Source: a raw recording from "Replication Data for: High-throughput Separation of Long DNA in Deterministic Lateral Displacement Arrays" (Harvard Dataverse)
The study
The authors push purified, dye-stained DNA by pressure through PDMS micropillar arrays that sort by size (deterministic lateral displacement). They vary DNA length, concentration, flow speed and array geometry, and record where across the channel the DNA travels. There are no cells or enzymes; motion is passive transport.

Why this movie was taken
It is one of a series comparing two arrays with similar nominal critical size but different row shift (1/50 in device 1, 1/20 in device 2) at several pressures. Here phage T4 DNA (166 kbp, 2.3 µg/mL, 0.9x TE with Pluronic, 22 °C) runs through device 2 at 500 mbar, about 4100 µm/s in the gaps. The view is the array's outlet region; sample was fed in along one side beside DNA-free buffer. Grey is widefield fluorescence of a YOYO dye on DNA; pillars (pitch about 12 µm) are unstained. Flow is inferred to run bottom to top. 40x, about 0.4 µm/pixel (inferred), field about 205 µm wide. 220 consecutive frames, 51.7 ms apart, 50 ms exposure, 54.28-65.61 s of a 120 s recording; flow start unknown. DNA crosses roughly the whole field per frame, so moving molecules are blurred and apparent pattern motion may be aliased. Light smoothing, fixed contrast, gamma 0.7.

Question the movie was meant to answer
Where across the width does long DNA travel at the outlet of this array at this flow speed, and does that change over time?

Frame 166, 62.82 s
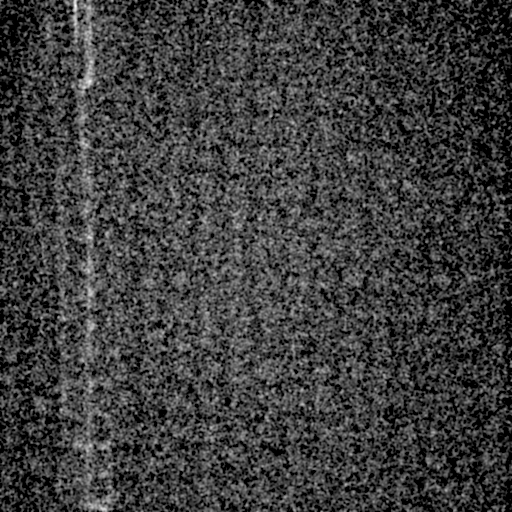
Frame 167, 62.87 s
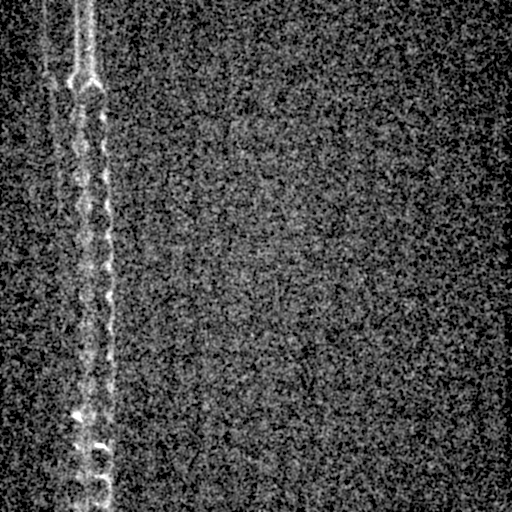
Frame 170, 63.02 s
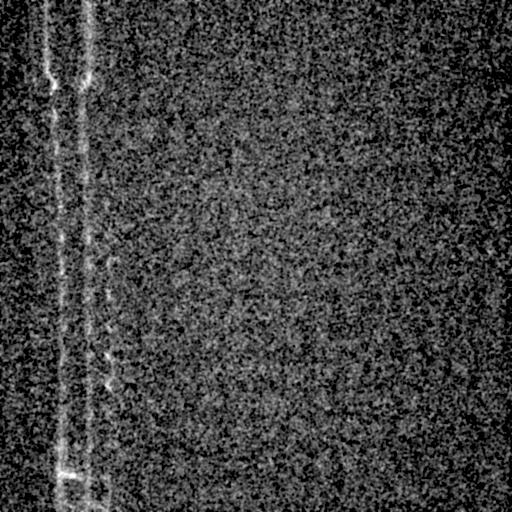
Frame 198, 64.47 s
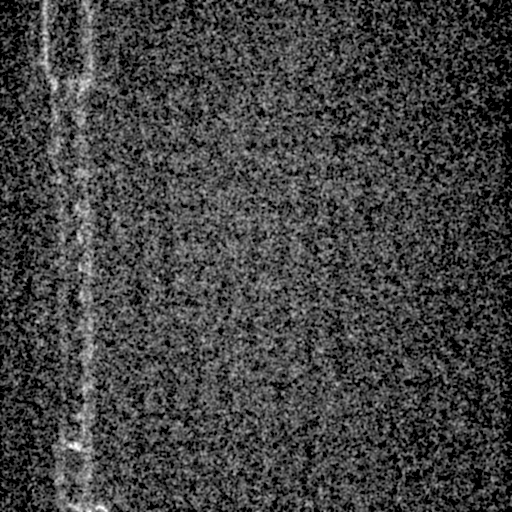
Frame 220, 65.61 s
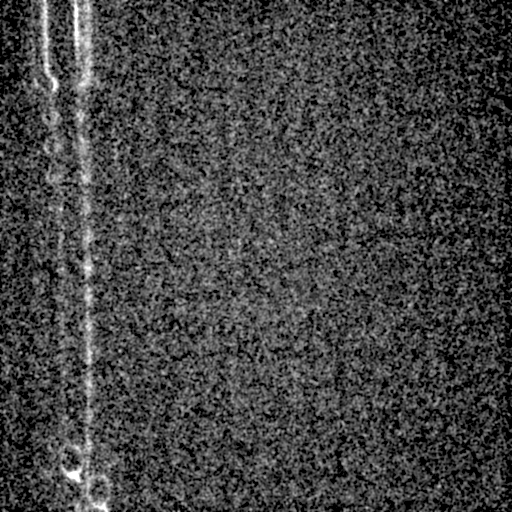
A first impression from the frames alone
Held DNA may act as a short-lived switch that sends DNA into the row beside the draped pillar. Seen, per the frame-by-frame notes: DNA marked one inner pillar site in 11 successive exposures (64.16-64.68 s) while the side lane stayed loaded to a varying degree. Catching moved to an outer pillar at 64.73 s and the outer row filled one exposure later. Similar inner-pillar order occurred at 56.09 and 57.23-57.28 s, and side-lane exit brightness averaged about twice normal one exposure after heavy inner draping. Free DNA should pass a pillar in milliseconds, so about 0.5 s implies holding or repeated replacement. Inference: draping on the inner column would move DNA back toward the hugged side, a sorting loss absent from the rigid-particle picture.

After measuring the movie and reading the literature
Stretched DNA changes lanes through gaps between pillars
In the last tilted pillar rows, bright DNA bars between successive pillars are followed by a brighter neighbouring lane in 21 of 22 cases, which fits ordinary sideways lane crossing; one gap stayed marked for half a second, but nothing shows that held DNA acts as a switch.

What could not be shown comes first. No molecule can be followed at this flow speed, no second movie at this speed was available, and the half-second mark is one event at one of four inner sites. So neither holding nor any switching by held DNA is established.

The movie shows long phage DNA leaving a sorting array that should push large objects to the right. The first reader saw DNA draped on pillars in the lowest rows and proposed a short-lived switch.

The mark is there: one inner gap was bright in 11 consecutive exposures, frames 192-202 (p=0.0005 at that site, about 0.01 after allowing for others). A fixed bar survives the minimum over those frames, which 0 of 150 shuffles match. A strand was probably held, but a burst of arrivals is not excluded: brightness and shape changed every frame and neighbouring gaps were busy.

The link to the side lane is firm within this movie. After 21 of the 22 heaviest inner-draping frames the side-lane exit was above its median one exposure later, against at most 18 in shifted-time controls; after the 22 lightest frames, 4. It survives load controls (r=0.38), and the main stream drops in the draping exposure (-0.31). Outer pillars and DNA-free gaps do not predict it.

This does not need holding. The link is as strong without the episode, gap brightness normally has almost no memory, and it predicts the episode's extra side-lane light by itself, though that test is weak for one event. Bars occur only in the lowest four measured gaps, where columns drift right, and inner bars tilt from lower right to upper left. The reading, inferred, is DNA crossing toward the hugged side: the zigzag expected when the array fails to displace it.

At 10 mbar one molecule stays in such a gap for 8 exposures and then slides into the left lane; two other marks there were brief. Light in the adjoining side lane stepped up at frame 170 and stayed. That lodged DNA snagged the later strand is untested.

The outer-pillar half fails: in 20 of 22 events DNA was already high in that row upstream, and the link disappears when this is controlled.

Could the recording create this? A 50 ms exposure blurs DNA into bars and makes successive molecules look like one held strand; it could produce the mark, but not the lagged link that controls lack. Averaging was not used for counts. The excerpt covers 11 s of 120 s, so the lodging and mark cannot be placed in the whole run.

The nearest paper opened is the source, which discusses zigzag and DNA spanning gaps but does not time gap crossings.

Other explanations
1. Switch: held DNA diverts other DNA (about 8%). FOR: side exit in frames 193-203 averages 97 against 71, the highest of 208 windows. AGAINST: gap brightness alone, trained before frame 166, predicts it (residual +3 to +10, rank 0.10-0.37), though this test has low power for one event and counts the held strand's own light. Coupling is equal without the episode (r=0.44).
2. Repeated replacement by a burst of arrivals, no hold (about 30% for the episode). FOR: brightness and shape change every frame; y 415 was busy too (120 against 68-75) and y 475 (126 against 81-93), main load rank 0.07. AGAINST: fixed bar in the 11-frame minimum, 0 of 150 shuffles; shuffling does not model a burst.
3. Shared upstream load only (about 7% for inner sites). FOR: part of the raw link. AGAINST: partial r=0.38; outer and DNA-free control gaps <=0.09. Preferred for the outer pillar.
4. Elastic instability switching streams (about 5%). FOR: vortex shedding and left-right switching in concentrated DNA (PMC10893274). AGAINST: C/C* about 0.15 here and no oscillation in autocorrelations; not tested by flow imaging.

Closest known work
Nearest: PMC9611613 (opened), the source paper: same data; zigzag of elongated DNA and DNA spanning gaps are stated. What is left as new is only the per-gap count and lag (21 of 22), and one half-second mark.
PMC10893274 (passages opened): DNA blobs grow and shed, flow switches left-right, polymers stuck at pillars' trailing edge; concentrated, collective.
PMC10603618 (passages opened): vortex pairs and waves between pillars; concentrated, collective.
PMC6630740 (passages opened): zigzag versus displacement with row shift for rigid spheres and red cells, simulated; no polymer.
PMC5827740 (abstract only): elasticity shifts critical size; particles.
Single-molecule hooking of DNA on posts is recalled as classic work; searches 21, 27, 33 and 38 found no open paper, so it is a lead only.

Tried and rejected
Long runs at other sites at threshold 100: none significant; in505 at 109 gave p=0.05 and out505 at 75 p=0.05, not kept. Floors at the other three inner sites: none. Outer-pillar switch: vanishes with outer-row load controlled. Extra side-lane output during the hold beyond gap brightness: none. A residual of -32 came from a predictor that included the lodged DNA's static light and was discarded. Persistent marks in 10x device 1 movies: little above shuffled order, gaps unresolved. In the 10 mbar movie slow molecules give high persistence everywhere, so only the tracked molecule was used. Not possible here: strobed imaging, sparse T4 at 500 mbar, short-DNA control in device 2.

